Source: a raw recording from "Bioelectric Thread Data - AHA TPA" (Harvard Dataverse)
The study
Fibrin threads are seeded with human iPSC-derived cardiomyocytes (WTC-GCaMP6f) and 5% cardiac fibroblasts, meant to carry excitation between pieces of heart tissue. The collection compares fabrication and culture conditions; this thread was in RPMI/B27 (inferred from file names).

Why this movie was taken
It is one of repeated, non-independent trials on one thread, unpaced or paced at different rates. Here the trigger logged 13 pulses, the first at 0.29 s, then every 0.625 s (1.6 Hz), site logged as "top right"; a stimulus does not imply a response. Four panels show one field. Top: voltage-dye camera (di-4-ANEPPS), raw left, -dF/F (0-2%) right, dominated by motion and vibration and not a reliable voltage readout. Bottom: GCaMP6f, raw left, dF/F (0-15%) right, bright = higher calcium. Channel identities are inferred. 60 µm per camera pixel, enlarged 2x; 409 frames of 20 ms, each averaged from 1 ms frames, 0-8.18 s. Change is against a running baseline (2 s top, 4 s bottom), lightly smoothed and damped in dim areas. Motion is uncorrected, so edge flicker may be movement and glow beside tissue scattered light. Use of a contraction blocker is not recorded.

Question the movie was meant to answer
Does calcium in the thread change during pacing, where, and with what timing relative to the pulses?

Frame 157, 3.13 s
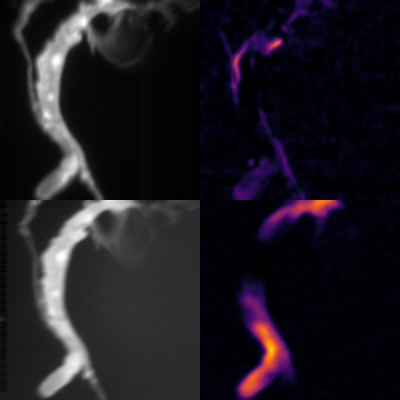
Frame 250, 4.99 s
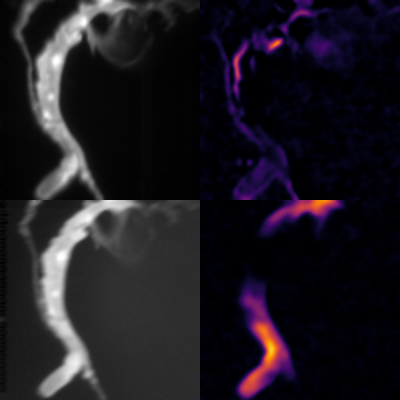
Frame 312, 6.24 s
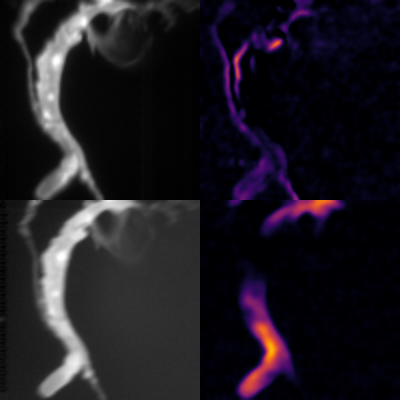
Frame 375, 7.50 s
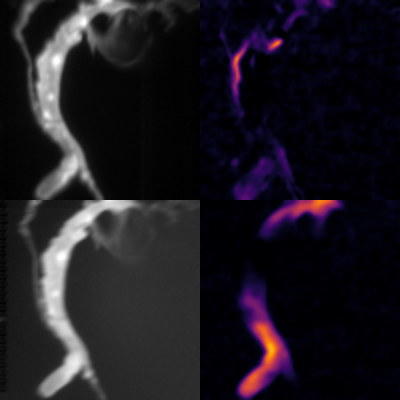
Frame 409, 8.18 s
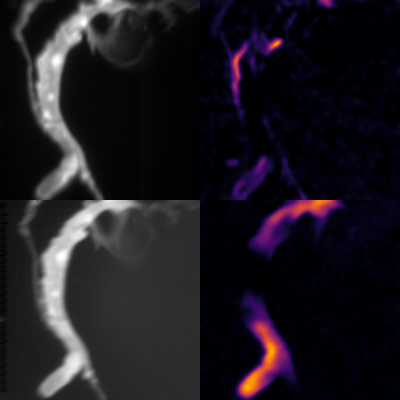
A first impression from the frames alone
Slow local calcium event in the side strand, independent of pacing. Seen: a small GCaMP6f patch appears at about 5.33-5.37 s, persists at 5.59 and 5.83 s while the main thread passes through different beat phases, then fades. A faint patch in the same area is fading at 0.00-0.22 s. The notes estimate a creep of 1-2 mm/s, several-fold slower than the paced wave. Inference: poorly coupled cells probably generate a spontaneous event that neither follows nor disturbs the paced beats. The speed is above that of typical intercellular calcium waves driven by messenger diffusion, so very slow electrical conduction through a sparse strand is as plausible as a chemical wave. The cell type, cardiomyocyte or other, is unknown.

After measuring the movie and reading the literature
Side strand keeps its own slow rhythm
In three of six recordings of one engineered human heart-muscle thread, a thin side strand lit up with calcium every 4 to 6 seconds from one spot without following each paced beat, and in the two faster-paced recordings the signal then hopped up the strand in steps.

A side strand of the paced thread shows its own slow calcium events: six, in three of six recordings, all on one thread. In the main movie a patch at the strand's bend rises at 5.33 s, 17 times above noise; a second patch higher up follows at 5.63 s and the top edge at 6.11 s. The faint patch at the start is the end of an earlier event. The strand hardly moves (under 0.05 camera pixel), and the raw and processed panels agree, so motion and display processing did not make it.

Before the favoured reading, what speaks against it. The notion that the strand ignores pacing is not fully secured: at 1.6 Hz the two node intervals are 9.06 and 10.06 pulse cycles, nearer whole numbers than expected (chance 0.014, test chosen afterwards, one interval from a cut-off event), and node phases lean together (p=0.058). At the top patch the same intervals are 9.29 and 10.05 cycles, and at 0.5 Hz the interval is 2.20 cycles. The strand thus does not answer each beat and no fixed ratio holds, but mild pulling by the pulses is open. Also, in the 0.5 Hz recording, strand transients are half as wide as main-thread beats, so they are not proven to be ordinary beats.

The first reading needs two corrections. The spread is stepwise rather than a creep: rows at the bend rise nearly together, then come pauses of 0.2-0.35 and 0.35-0.5 s, giving 1.4-1.9 mm/s overall. And the event leaves the field instead of fading in place. The upward order held in three of three fully followed events. In one 0.5 Hz trial both events stayed at the bend; injected test events show spread would have been seen, and that the three event-free trials are truly empty for their 8 s.

The likeliest cause, about 60%, is an automatic group of iPSC-cardiomyocytes, largely shielded from the main thread and weakly linked to neighbouring groups. That is inference: there is no usable voltage signal, no stain and no drug test. Stem-cell cardiomyocytes can beat this slowly alone, and uncoupling makes conduction discontinuous. A diffusion-type wave is over a hundred times slower, but a chemical step across the dim gaps is possible.

The record does not mention this and no source paper was found. The nearest work opened concerns coupled iPSC-cardiomyocyte spheroids and parasystole. What remains new is a naturally formed case in a conduction thread. Longer recordings at several rates, channel and gap-junction block, and staining would decide it.

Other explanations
1) Chemical intercellular wave (IP3/Ca or ATP), about 15%. For: slow, not beat-by-beat; transients half as wide as the main thread's in 006, so not proven to be ordinary beats. Against: 1.4-1.9 mm/s is over 100 times the 4-9 um/s diffusion-like wave in rat myocytes (PMC7771078); rows 13-18 rise within about 40 ms. Optical blur of one small node could fake that near-simultaneity, so a chemical step across the gaps is not excluded.
2) Focus modulated by, or locked to, the pulses (9:1 to 10:1), or rare entry of paced beats, about 20%. For: near-integer node intervals and phase clustering at 1.6 Hz. Against: 2.20 cycles in 006; different ratios in 017 and 018; node delays after the preceding pulse of 0.04, 0.51, 0.56 s at 1.6 Hz and 1.31, 1.71 s at 0.5 Hz.
3) Independent foci firing in order by chance, under 4%: same order in 3 of 3 fully followed events.
4) Motion, scatter or debris, under 1%. A drifting speck exists in 018 but moves separately. The 0.5-0.7% in-phase brightening of the strand at 0.5 Hz also occurs in empty background at lower size and is best read as scattered light; a small paced strand response at 0.5 Hz is not strictly excluded.
5) Fibroblast or injured-cell transients: untested. GCaMP is stated only for the iPSC line, which favours iPSC-derived cells.

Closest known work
Nearest: PMC12900431 (opened in passages): hiPSC-CM spheroids as forced oscillators, N:M locking, parasystole model with delay into and out of the focus. Same: automatic human iPSC-CM focus against a periodic stimulus. Differs: deliberately coupled spheroid pairs at 0.33-1.26 Hz. Left as new: a naturally occurring focus in a side strand of an engineered thread, with stepwise spread and, in 2 of 6 events, none.
PMC3123623 (opened): cardiomyocytes joined by fibroblasts; delays average 3 ms (one fibroblast) and 11 ms (two), intermittent loss of synchrony. Delays here are 200-500 ms per gap, over many unresolved cells.
PMC4201087 (opened): review; uncoupling gives discontinuous slow propagation and, when extreme, block.
PMC7771078 (opened): Ca waves after laser injury, 4-9 um/s, over 100-fold slower.
PMC8178324 (opened): single hES-cardiomyocyte beat intervals 0.44-7.2 s, which include 4.4-6.3 s.
PMC517946 (opened): separate myocytes beat independently until joined.
PMC5877903 (opened): pacemaker-cluster model; no matching result.
PMC4452796 (not opened): unstable spontaneous activity in monolayers.

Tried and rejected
Strand motion (none). Paced-template removal over the whole field: patch stays. Other bright spots: noisy left edge and a drifting speck in 018. Smooth creep: replaced by steps, also without spatial smoothing across rows. Injection test for missed events: absence in 001, 003, 004 and of spread in 006 is real at this sensitivity. Automatic event threshold missed the 006 events because glow inflated the noise; windowed half-rise used instead. My earlier statement that the transients are of the beat-like class was untested and is withdrawn: in 006 they are half as wide as the main thread's. The main-thread width at 1.6 Hz came out unusable (a check algorithm failed) and is not used. Two last searches were refused, so the literature check is incomplete.
Processing: 20 ms averaging, running baseline and display damping cannot create a local patch that also appears in the raw panel; they do limit timing to about 20-40 ms, and 60 um pixels plus blur limit what is resolved within a patch. The 8 s length limits each trial to one interval.

